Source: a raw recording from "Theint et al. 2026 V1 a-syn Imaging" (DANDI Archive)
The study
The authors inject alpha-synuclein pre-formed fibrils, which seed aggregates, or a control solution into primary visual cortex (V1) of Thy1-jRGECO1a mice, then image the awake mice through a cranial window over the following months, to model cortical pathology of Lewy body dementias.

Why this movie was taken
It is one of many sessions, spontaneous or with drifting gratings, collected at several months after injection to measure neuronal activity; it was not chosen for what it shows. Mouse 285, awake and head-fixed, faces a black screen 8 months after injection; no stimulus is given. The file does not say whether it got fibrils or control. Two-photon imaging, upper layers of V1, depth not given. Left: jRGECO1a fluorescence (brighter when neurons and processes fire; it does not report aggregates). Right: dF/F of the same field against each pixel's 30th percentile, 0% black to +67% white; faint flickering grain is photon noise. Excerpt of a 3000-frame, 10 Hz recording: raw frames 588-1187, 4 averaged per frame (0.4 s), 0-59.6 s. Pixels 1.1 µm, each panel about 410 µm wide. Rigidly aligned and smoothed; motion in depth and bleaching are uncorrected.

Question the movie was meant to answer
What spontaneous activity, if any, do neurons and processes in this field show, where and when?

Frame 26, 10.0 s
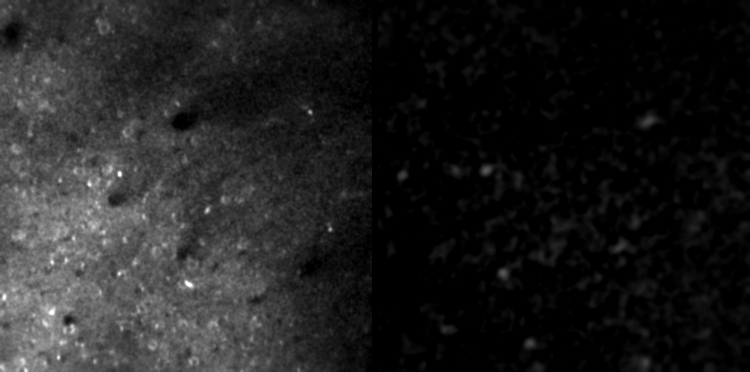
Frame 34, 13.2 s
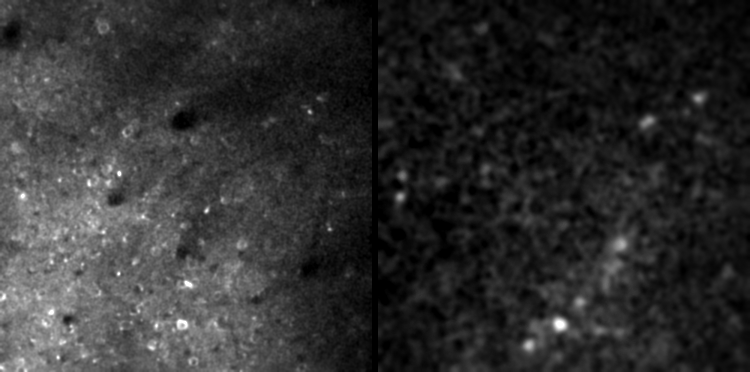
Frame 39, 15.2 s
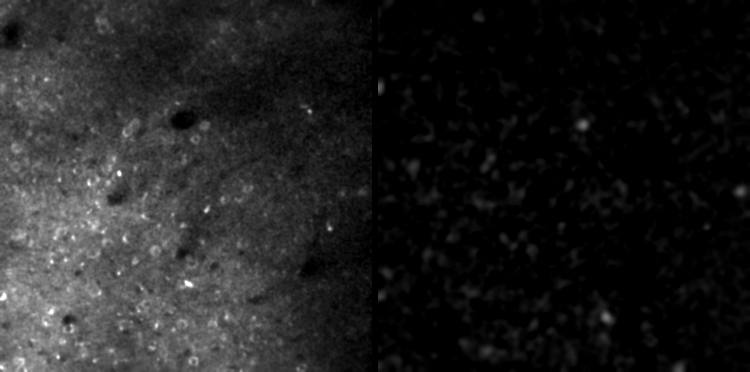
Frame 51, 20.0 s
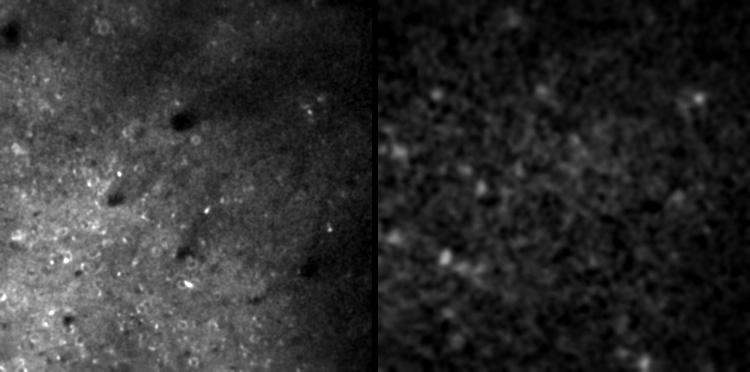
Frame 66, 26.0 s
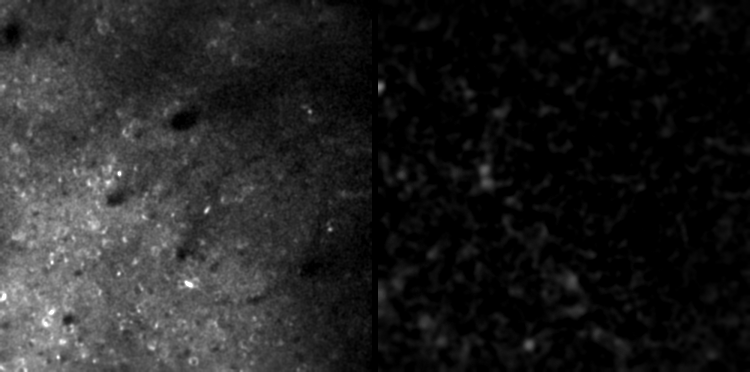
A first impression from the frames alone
A small pool of somata is reused in different combinations. Seen, matched by eye: about four neighbouring sites recur. One is active at 18.4, 32.0, 35.6–36.0, 46.4–47.6, 50.8 and 52.4 s; one at 20.0–20.4, 32.0 and 36.0 s; one at 36.0, 40.8, 42.4, 52.4, 54.4 and 59.2 s; one at 8.4, 32.0, 42.4 and 52.4 s. Three of them are active together at 32.0 s, three at 36.0 s and three at 52.4 s, with different membership. The notes stress turnover among groups; this suggests the turnover partly draws on a limited local pool. Established: spontaneous cortical activity can reuse neuronal ensembles. Inference: this pool is such an ensemble, or simply a few cells with high firing rates.

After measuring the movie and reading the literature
Four busy cells overlap about as chance predicts
Four nearby spots in a mouse's visual cortex light up again and again in different combinations over one minute, but their three triple overlaps are not clearly more than busy cells would give by chance when the whole field is sometimes more active.

Tests that could not be run come first. The first reader asked for the full five minutes, deconvolution, and comparison with gratings and other months. Only a 60 s excerpt is available, and neither of the same mouse's other movies matches this field. What follows concerns four sites, three triple episodes and one minute in one mouse whose injection is unknown.

Seen: the four spots are real and recur. Of 22 listed site-times, 19 exceed 3 SD; all three named triples, at 32.0, 36.0 and 52.4 s, are present, though only one survives 4 SD as a single-frame triple. Each site returns to within about 2 µm. D may not be a soma, and overlap in depth cannot be excluded.

Not a small pool: 32 of 32 sites within 80 µm fired at least twice, and the four made 35 of 181 local onsets. They are simply among the busier sites.

Are the overlaps special? Activity across the field rises and falls together (count variance 27 against 9 for independent shifts), so the null must keep each site's rate and each moment's field-wide level. Then two or more of the four coincide in 8 bins against 7.4 expected, three or more in 3 against 1.0 (p 0.05-0.08 over repeat runs), before correcting for choosing the four by eye. Of 2320 equally busy local quartets, 6.7% do as well. Pairs co-active in the first half do not recur in the second, and all three triples fall in the second half.

Evidence the other way: across 42 overlapping choices of threshold, bin width and phase, the triple count lies above expectation in 37, with p below 0.05 in 2. Frame-wise tests look significant, though they count episodes twice. The field as a whole has a small pair excess (z 4.65). A planted quartet sharing four bins was only marginally detected, so a weak ensemble could be missed.

Processing: averaging to 0.4 s, wide smoothing and the 30th-percentile baseline cannot invent recurrence at fixed places; I measured the fluorescence panel against local surround. But 0.4 s averaging hides firing order and can turn near-coincidence into coincidence, the single plane merges depths, and the one-minute excerpt limits power and may favour a busy stretch. Uncorrected motion in depth may add to the shared fluctuation (r=-0.67 between active count and template similarity).

So the reader's second option, busy cells, fits best, with shared fluctuation added; the cause is untested. Overlapping spontaneous ensembles in this cortex are published (PMC8376248). The source paper could not be opened. Nothing new is established.

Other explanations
1. Genuine, weak overlapping ensemble (about 17%). For: the consistent lean above expectation in 37 of 42 settings. Against: the named triples are only three episodes, all in one half; the frame-wise excess counts two of them twice (36.0/36.4, 52.4/52.8 s); matched quartets do as well; no split-half persistence. Power is limited: a planted set sharing 6 bins was found (p 0.001), one sharing 4 bins only marginally (p 0.038). The plant was put into the event table, not into the pixels.
2. Motion in depth or residual shift (about 5%). Site correlation with template similarity is -0.26 (D) to 0.05; residual shift at most 0.4 px; template similarity is ordinary at 32.0, 36.0, 52.4 s but low at 8.4 s (z -3.8). Field-wide, active-site count correlates with template similarity at r=-0.67; activity itself lowers that measure, so motion in depth is not fully excluded as a contributor to shared fluctuation.
3. Different cells taken for one (about 3%). Centroid scatter 0.5-2.1 µm speaks against it; cells overlapping in depth cannot be excluded.
4. Photon noise: excluded for strong events; possible for the three weak listed ones.
5. Alpha-synuclein effect: not testable; injection group unknown, aggregates not imaged.

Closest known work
PMC8376248 (opened), nearest: spontaneous ensembles in layer 2/3 of awake mouse visual cortex; about 50% of neurons in one stable ensemble, fewer than 20% in more than one; coactivity tested against circular-shift surrogates. Same: region, state, cells recurring in more than one group. Differs: GCaMP6, multiplane, weeks of tracking, statistically defined ensembles. Left as new here: nothing established; only that one quartet in one minute of an injected cortex does not clearly pass a stricter null.
PMC8643497 (opened): striatal fibril seeding, awake somatosensory cortex; pairwise correlation raised during whisking, unchanged in stationary epochs. Same: fibril model and correlation. Differs: region, injection site, known groups.
PMC5519560 (abstract only): coherent V1 neuropil fluctuations, a shared signal that could inflate coincidences. Differs: visual responses.

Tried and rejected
- Frame-wise circular shift (p 0.0008 for triples at 3 SD): rejected as proof because it ignores field-wide fluctuation and counts one episode twice. With onsets widened to 3 frames p is 0.14 at 3 SD and 0.039 at 4 SD.
- Frame-wise count-preserving null (338 against 137 recurring local triples): it destroys event duration and allows near-duplicate sites. With separated sites and binned onsets, local quartets with at least 2 triple bins are 153 against 122 (null maximum 173).
- Distance dependence: ratios 0.96-1.04, so no clear local structure.
- Following the sites into the same mouse's other movies: registration 0.11 and 0.07; fields look different.
- Positive control in real data: split-half pair structure is found in the gratings movie of mouse 285 (z 5.1), where stimulus-driven co-activity is expected.
- Not run: deconvolution and full 5-min test (only this excerpt is available); regression on a separate neuropil trace (field-wide active count was used instead); comparison with gratings-evoked sets or other months (no matching field).

